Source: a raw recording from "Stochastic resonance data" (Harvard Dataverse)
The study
The authors patch-clamp single cells isolated from the rabbit sinoatrial node, the heart's pacemaker, inject sine-wave or noise currents of different amplitudes in perforated-patch current clamp, and image calcium, to examine what part stochastic resonance (noise affecting the response to weak signals) might play in them.

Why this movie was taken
It is one of forty calcium recordings made with noise currents of several amplitudes; it was not picked for what it shows. Left: calcium indicator fluorescence (dye not recorded), grey, fixed contrast. Right: the same field as smoothed dF/F, black 0 to white 1.19, relative values only; movement or focus shifts also show there. 600 frames of 50 ms, 0-30 s, each averaging 5 camera frames (rate inferred from the voltage trace), binned 3x3. No stimulus 0-10 s (frames 1-200), 50 pA white noise 10-20 s (201-400), none 20-30 s (401-600). No drug listed; voltage not shown; pixel size unknown. No label marks the patched cell; other cells or debris may be in view. Straight horizontal steps or a fine grid are probably camera artefacts.

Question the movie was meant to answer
Does calcium activity in the cell differ before, during and after the noise current, and if so, where and when?

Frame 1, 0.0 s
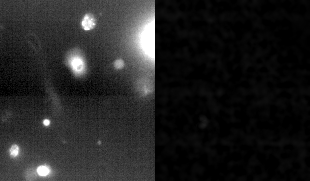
These are cells isolated from the rabbit sinoatrial node and loaded with a calcium indicator. In a working pacemaker cell, funny current, calcium channels and sodium-calcium exchange drive the slow diastolic depolarization. Ryanodine receptors add local calcium releases late in diastole, whose calcium leaves through the exchanger as inward current. Each action potential then opens L-type channels and triggers a cell-wide transient, which SERCA clears. Some isolated node cells are known from other work to be dormant, with local releases but no regular action potentials. The experiment asks whether 50 pA of white noise, from 10 to 20 s, changes such activity, perhaps by carrying a subthreshold membrane across threshold.

At this moment, before any current, no cell shows a calcium transient, since dF/F is near zero almost everywhere. The best candidate for a living pacemaker cell is the dim, slender, slightly bent body left of centre, whose low fluorescence would fit low resting calcium, though dye loading or focus could also make it dim. The bright, rounded, granular bodies are probably injured, calcium-overloaded cells or debris. The only dF/F signal is a weak crescent at the small bright sphere beside the slender body's lower end, which suggests slight movement more than release. One frame cannot separate quiescence from a diastolic interval.

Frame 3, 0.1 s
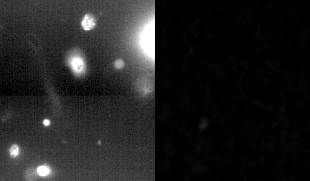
The cells stay at baseline over this 0.1 s. The slender body, the likeliest pacemaker cell, shows neither a cell-wide transient nor a local release above the noise, so nothing here suggests an action potential opening its L-type channels or ryanodine receptors firing in a large cluster. That does not yet make it dormant: in other recordings, spontaneously beating rabbit node cells cycle every few hundred milliseconds, so this interval fits easily within one diastole. Small releases could also go undetected in so dim a cell.

The weak dF/F crescent at the small bright sphere persists with only a slight change of outline. A brief calcium release would be expected to rise and decay, so a steady, one-sided signal still fits a sphere sitting slightly off its reference position better than calcium cycling. The rounded, granular bodies show no clear change either, consistent with injured cells or debris.

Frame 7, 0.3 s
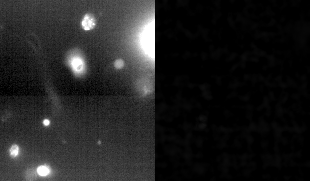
The slender cell still shows no calcium release that can be told from noise. Late in this interval a faint dF/F patch lies over the thicker lower part of its body, where a few ryanodine receptor clusters opening would look much like this. But it is no larger than the fluctuations this dim cell shows from moment to moment, and a small change in the dim fluorescence beneath it is enough to produce it. A real release should rise clearly above those fluctuations and then spread or decay along the cell. No cell-wide transient has occurred either, so neither ryanodine receptors nor L-type channels give any sign of large-scale opening. No current is being injected, and this short quiet stretch still fits within one diastole.

At the small bright sphere, the crescent weakens and breaks into two lobes at its edge, which suggests a small positional shift rather than calcium release. The rounded bodies remain unchanged.

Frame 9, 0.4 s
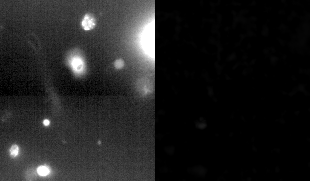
The slender cell stays quiet. The faint patch over its thicker lower part nearly disappears, then returns as a narrow streak no stronger than before, without spreading along the cell. Ryanodine receptors recruiting their neighbours, or an action potential opening L-type channels, would have produced a growing or cell-wide rise, so this is best read as noise in a dim cell, though a very weak local release cannot be excluded. The quiet so far is short enough for one diastolic interval to cover it.

The signal at the small sphere strengthens along its lower edge, and very faint signals lie over two other bright bodies nearby. The sphere is the only one that moves noticeably; the other bodies hold their places, so there is no common shift of the field. Their weak signals more probably come from a slow change in brightness, and none of them suggests calcium cycling.

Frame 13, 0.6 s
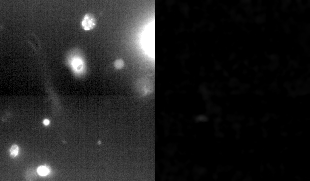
The slender cell remains without a detectable calcium rise. By 0.6 s a faint streak follows its bend toward the lower end, the place where either ryanodine receptor clusters recruiting their neighbours or the foot of an action-potential transient would appear. However, it stays within the ordinary fluctuation of this dim cell, so it is not evidence of either. With no current injected, the membrane is probably still below threshold, although 0.6 s without a beat cannot yet separate a dormant cell from a slowly firing one.

Over the last two frames, the small sphere's signal switches from its lower to its upper edge, and the sphere sits slightly higher, while the other bright bodies hold their places. The sphere therefore moves on its own, without a calcium rise in the cell that could drive a contraction. It is probably a loose particle or cell fragment wandering in the bath.

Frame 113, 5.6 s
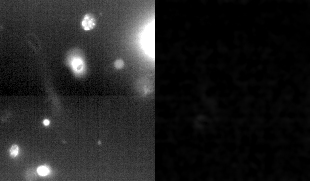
The slender cell, the likeliest pacemaker cell, is quiet. From 0.6 to 5.6 s it shows no calcium transient at either end or in the middle, and only a faint dF/F haze appears over its thicker part near 5.6 s, within the range of this dim cell's fluctuations. Rabbit node cells selected as normally beating complete a cycle in less than half a second (PMC3695077), so such a cell would have fired about ten times or more in this stretch. The cell is therefore probably dormant, or firing very slowly, although local releases too weak to see could still be occurring.

The small sphere's signal moves from its lower to its upper edge, then to both, without any calcium rise in the cell. It goes on wandering in a quiet cell, which points to drift or vibration rather than contraction. This quiet state is the baseline for the noise current.

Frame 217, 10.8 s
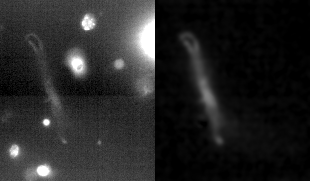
The slender cell has fired a cell-wide calcium transient, about 0.55 s after the noise current began. It was quiet through the rest of the pre-noise period and shows no clear local release from 10.2 to 10.5 s. Then both ends and the middle begin to rise in the same 50 ms frame and are near their peaks one frame later, strongest in the thicker part. A calcium wave would normally creep along the cell, so this near-synchronous rise points to an action potential opening L-type channels and triggering ryanodine receptors throughout. The signal falls markedly by 10.8 s, presumably through SERCA and sodium-calcium exchange.

The cell is therefore alive and excitable, not permanently silent, while the rounded bodies do not respond. The timing fits noise carrying the membrane across threshold, and the preceding ten seconds of silence make a coincidental spontaneous beat less likely, although one event cannot exclude it.

The small sphere's crescent gives way to a dark spot during the transient. The sphere itself does not dim, while haze from the active cell brightens around it, so the spot is not a calcium signal and does not require contraction.

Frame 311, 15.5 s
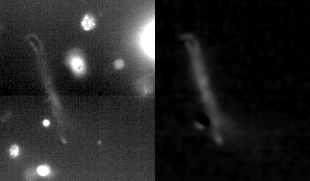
The slender cell now cycles repeatedly during the noise, with ten cell-wide transients from 10.6 to 15.4 s at intervals of about 0.45-0.65 s, after complete silence before it. Each clears to near baseline within about 0.2-0.3 s, presumably through SERCA and sodium-calcium exchange. The way each beat starts is changing. In the first two the middle and ends rise together, but by 13.9 s the thicker middle leads the ends by about 50 ms. At 15.3 s the middle is intense while the ends rise only faintly, and by the next frame the whole cell is raised. Local releases have probably grown into late diastole as repeated calcium entry loaded the stores, and their exchanger current may help trigger the action potential. Alternatively, the action potential's own release has become less even. Both ends fill too quickly for an ordinary wave.

After the peak the looped upper end and lower tip draw slightly toward the middle, which suggests a weak contraction. The small sphere is a dark-bright pair at 15.5 s, but it was already drifting before the calcium rise, so its movement is not good evidence of contraction.

Repetitive firing fits noise-driven activity, but only comparison after 20 s can show whether it needs the current.

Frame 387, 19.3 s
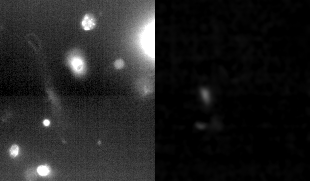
The slender cell keeps cycling late in the noise, with six more cell-wide transients from about 15.9 to 18.9 s, 0.55-0.6 s apart, and each begins in the thicker middle. The ends follow about 40-100 ms later. The longest lead is at 18.8 s: the cell is at baseline at 18.7 s, then calcium rises strongly in the middle while both ends stay almost dark. Ryanodine receptor clusters probably open there first, and the exchanger current they feed, added to the injected noise, could help bring the membrane to threshold. By 18.9 s the whole cell is raised, probably by an action potential; without voltage, an unusually fast wave remains possible. Calcium falls in the middle first, so the ends are nearly level with it by about 19.05 s, and the cell is almost cleared by 19.2 s.

In this stretch the releases tend to begin in the half of the thick part nearer the looped end. At 19.3 s a smaller release appears at nearly that site, about half a second after the last. This favours the local-release reading of the earlier lead, and suggests a preferred release region. Whether this new release triggers another transient is not yet visible.

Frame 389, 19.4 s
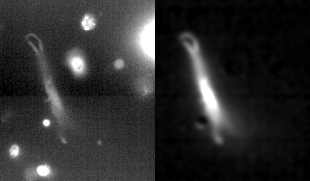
The local release noted at 19.3 s does lead to another cell-wide transient. Calcium first grows in the thicker middle while both ends stay nearly dark, probably because opening ryanodine receptor clusters recruit their neighbours. One frame later the looped upper end and lower tip are both raised. No front is seen moving along the slender upper arm, so an action potential opening L-type channels throughout the cell explains this jump better than a wave, although a very fast wave cannot be excluded.

This repeats the order seen at 18.8 s, about half a second later. The visible lead makes merely uneven release during the action potential less likely, and fits exchanger current helping the membrane to threshold. Cause remains open, since the injected noise could itself depolarize the cell and provoke the early release.

The small sphere's dark spot appears only with the cell-wide rise, so contraction or haze from the brighter cell remains possible.

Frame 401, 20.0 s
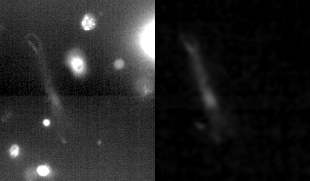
The slender cell finishes one full transient, then makes a weaker one that still reaches both ends. At 19.5 s calcium is high from looped end to lower tip; the middle then falls fastest, so it is nearly level with the upper arm one frame later. Most calcium clears by 19.6 s, presumably through SERCA and sodium-calcium exchange, and the cell is near baseline by 19.7 s.

At 19.8 s the thicker middle releases again, about half a second after the previous start, this time beginning nearer the lower tip. By 19.9 s the middle is intense and the ends have begun to rise; one frame later calcium is raised from looped end to tip, but the ends reach less than half their usual height. By 20.0 s the middle has collapsed. Ryanodine receptors in the middle can therefore still fire strongly while the rest of the cell is recruited only partly. A small or late action potential could do this, as could a fast but weakening spread of release; without voltage they cannot be separated.

The sphere's dark spot appears while the release is still local, before the ends rise, which favours haze from the brighter middle over whole-cell contraction. The noise now ends; continued cycling would show whether it is needed.

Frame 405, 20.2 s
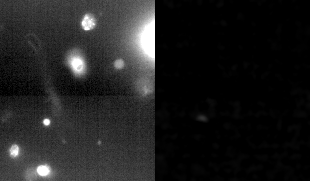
The slender cell clears its last noise-era transient and returns to diastolic calcium, with no new release in the first 0.2 s after the current stops. At 20.0 s calcium is still raised from the looped end to the lower tip, the remainder of a weak transient that recruited the ends only partly. The ends and upper arm fade first, and the thicker middle, especially its lower part, keeps a shrinking patch until about 20.2 s. SERCA and sodium-calcium exchange presumably do this clearing, with the middle last probably because it released most calcium.

Recent releases began about half a second apart, so the next would be due near 20.3 s, and this quiet is not yet evidence that firing needs the noise.

The sphere's signal passes from its lower to its upper edge as calcium falls, but it made similar shifts in the quiet cell, so this need not mean relaxation after contraction.

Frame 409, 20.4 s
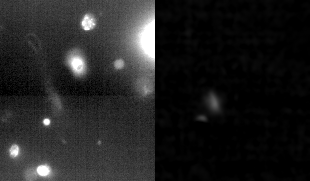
The slender cell makes a new local calcium release about 0.4 s after the noise stops, so it can release without concurrent injected current. Calcium stays at baseline until one of the two frames at 20.4 s, then rises in the thicker middle while the looped end and upper arm show no rise above the mottling. The release begins in the lower part of the thick region, as at 19.8 s, and not nearer the looped end as at 18.8 and 19.3 s. Ryanodine receptor clusters at more than one place in this region can therefore start a release, probably once SERCA has refilled their stores.

This weakens the idea that injected noise directly provokes every early release, but the cell may still be running on calcium loaded during the noise-era firing. The release comes about 0.6 s after the previous one began, slightly later than the recent half-second spacing; with frames this coarse, one interval cannot show slowing. It is not yet visible whether exchanger current will now carry the membrane to threshold.

The small sphere's signal stays at its upper edge, so it gives no sign of contraction.

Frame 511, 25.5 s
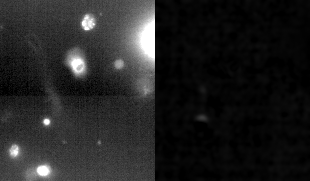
The slender cell has lost its cell-wide transients and winds down through isolated local releases. The 20.4 s release peaks at 20.5 s at roughly half the noise-era height in the middle, while the ends rise only to about a tenth of theirs, so it recruits the cell poorly. Further releases at about 21.4, 22.3, 23.8, 24.7 and 25.1 s stay essentially in the thicker middle. They generally shrink, although the 23.8 s one is stronger than the one before. Ryanodine receptors are probably still opening on stores filled during the firing, with too little exchanger current to reach threshold.

The patch at 25.1 s, gone by 25.2 s, is about a tenth of a noise-era peak or less, but it is confined to the cell and clearly above its fluctuations. The sphere's shifts do not explain it. The releases arise in both the lower and upper parts of the thick region, so no single cluster drives them.

Such releases were not seen before the noise, so the cell has not simply returned to its first state. The loss of whole-cell firing fits firing sustained by the noise, but slow spontaneous firing beyond this stretch remains possible.

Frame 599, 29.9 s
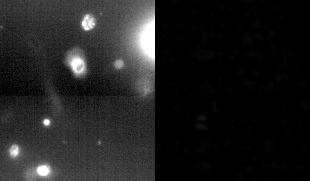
The slender cell is quiet almost 10 s after the noise stopped, after two last faint releases at about 26.8 and 29.1 s, both in the lower part of its thicker middle. From 29.3 to 29.9 s it shows no cell-wide transient and no release above its fluctuations. Ryanodine receptor clusters are probably now opening too rarely and too weakly to feed much exchanger current, perhaps because the stores refill more slowly without repeated calcium entry, though releases too small for so dim a cell could be missed.

The small sphere's signal still changes between one lower lobe and a lobe on each edge, so its shifts do not require contraction.

Across the recording, the cell is silent before the noise, cycles repeatedly during it, then makes local releases that shrink and become rarer. That fits noise-sustained firing with an aftermath of loaded stores, but one trial cannot prove causation or exclude slow spontaneous firing.

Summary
The slender sinoatrial cell has a pacemaker's working parts but was silent until noise was injected, probably because its membrane stayed below threshold; voltage is not shown. Along its whole length there is no calcium transient from 0 to 10.5 s. It fired about 0.55 s after noise onset, then produced 18 transients by 20 s, on average 0.54 s apart, the last one weak. The first rose everywhere within one frame, so an action potential probably opened L-type channels and triggered ryanodine receptors throughout; SERCA and sodium-calcium exchange presumably cleared the calcium. As the train went on, the thicker middle increasingly rose before the ends, so local release may have come to feed exchanger current into late diastole.

After the noise, the middle made a release at 20.5 s that barely reached the ends, then local ones near 21.4, 22.3, 23.8, 24.7 and 25.1 s, and faint ones near 26.8 and 29.1 s. By 29.9 s the cell was quiet. The rounded bodies, probably injured cells or debris, never cycled, and the small sphere wandered throughout.

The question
Yes, calcium activity differs clearly between the three periods. Before noise (0-10 s) the slender cell shows no transient and no release distinguishable from noise. During it, repeated cell-wide transients run from about 10.6 to 19.9 s, strongest in the thicker middle. Afterwards only shrinking, mostly local releases persist in that middle, and 29.3-29.9 s is quiet. Releases too small for so dim a cell cannot be excluded. The movie answers where and when clearly, but cause only partly: one trial, without voltage or other amplitudes, cannot establish stochastic resonance. Other recordings of the deposit show that the response varies: one cell went from two to six transients under the same listed current, while another that was already beating became less regular.

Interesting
1. The cell fired almost regularly, at roughly 0.45-0.65 s intervals (variation about 11%), although the input was random. Another cell of the deposit beat about every 0.55 s without current. Noise may switch on an intrinsic oscillator rather than trigger each beat. Sure of the regularity, unsure of the cause: a depolarizing offset could do the same. Test: record voltage, vary noise seed and amplitude, and compare with steady current.

2. Local releases outlasted the noise by about 9 s, generally weakening, although none was seen before it. The middle's resting signal also rose slightly during the train and fell afterwards, though slow focus drift may contribute to the fall. Calcium entry during firing may have loaded the stores, which then ran down. Sure of the releases, moderately of the explanation. Test: measure caffeine-released calcium before and after noise, and vary noise duration.

3. The middle's lead over the ends grew from about 10 ms or less in the first two beats to 40-100 ms late in the train (estimated between 50 ms frames). The same cell shape gave no lead at first, so easier detection in the thick part does not explain it. Releases started in both the upper and lower parts of this region, so several release sites probably share the role. Moderately sure. Test: image faster with voltage, apply ryanodine, and map receptors afterwards.

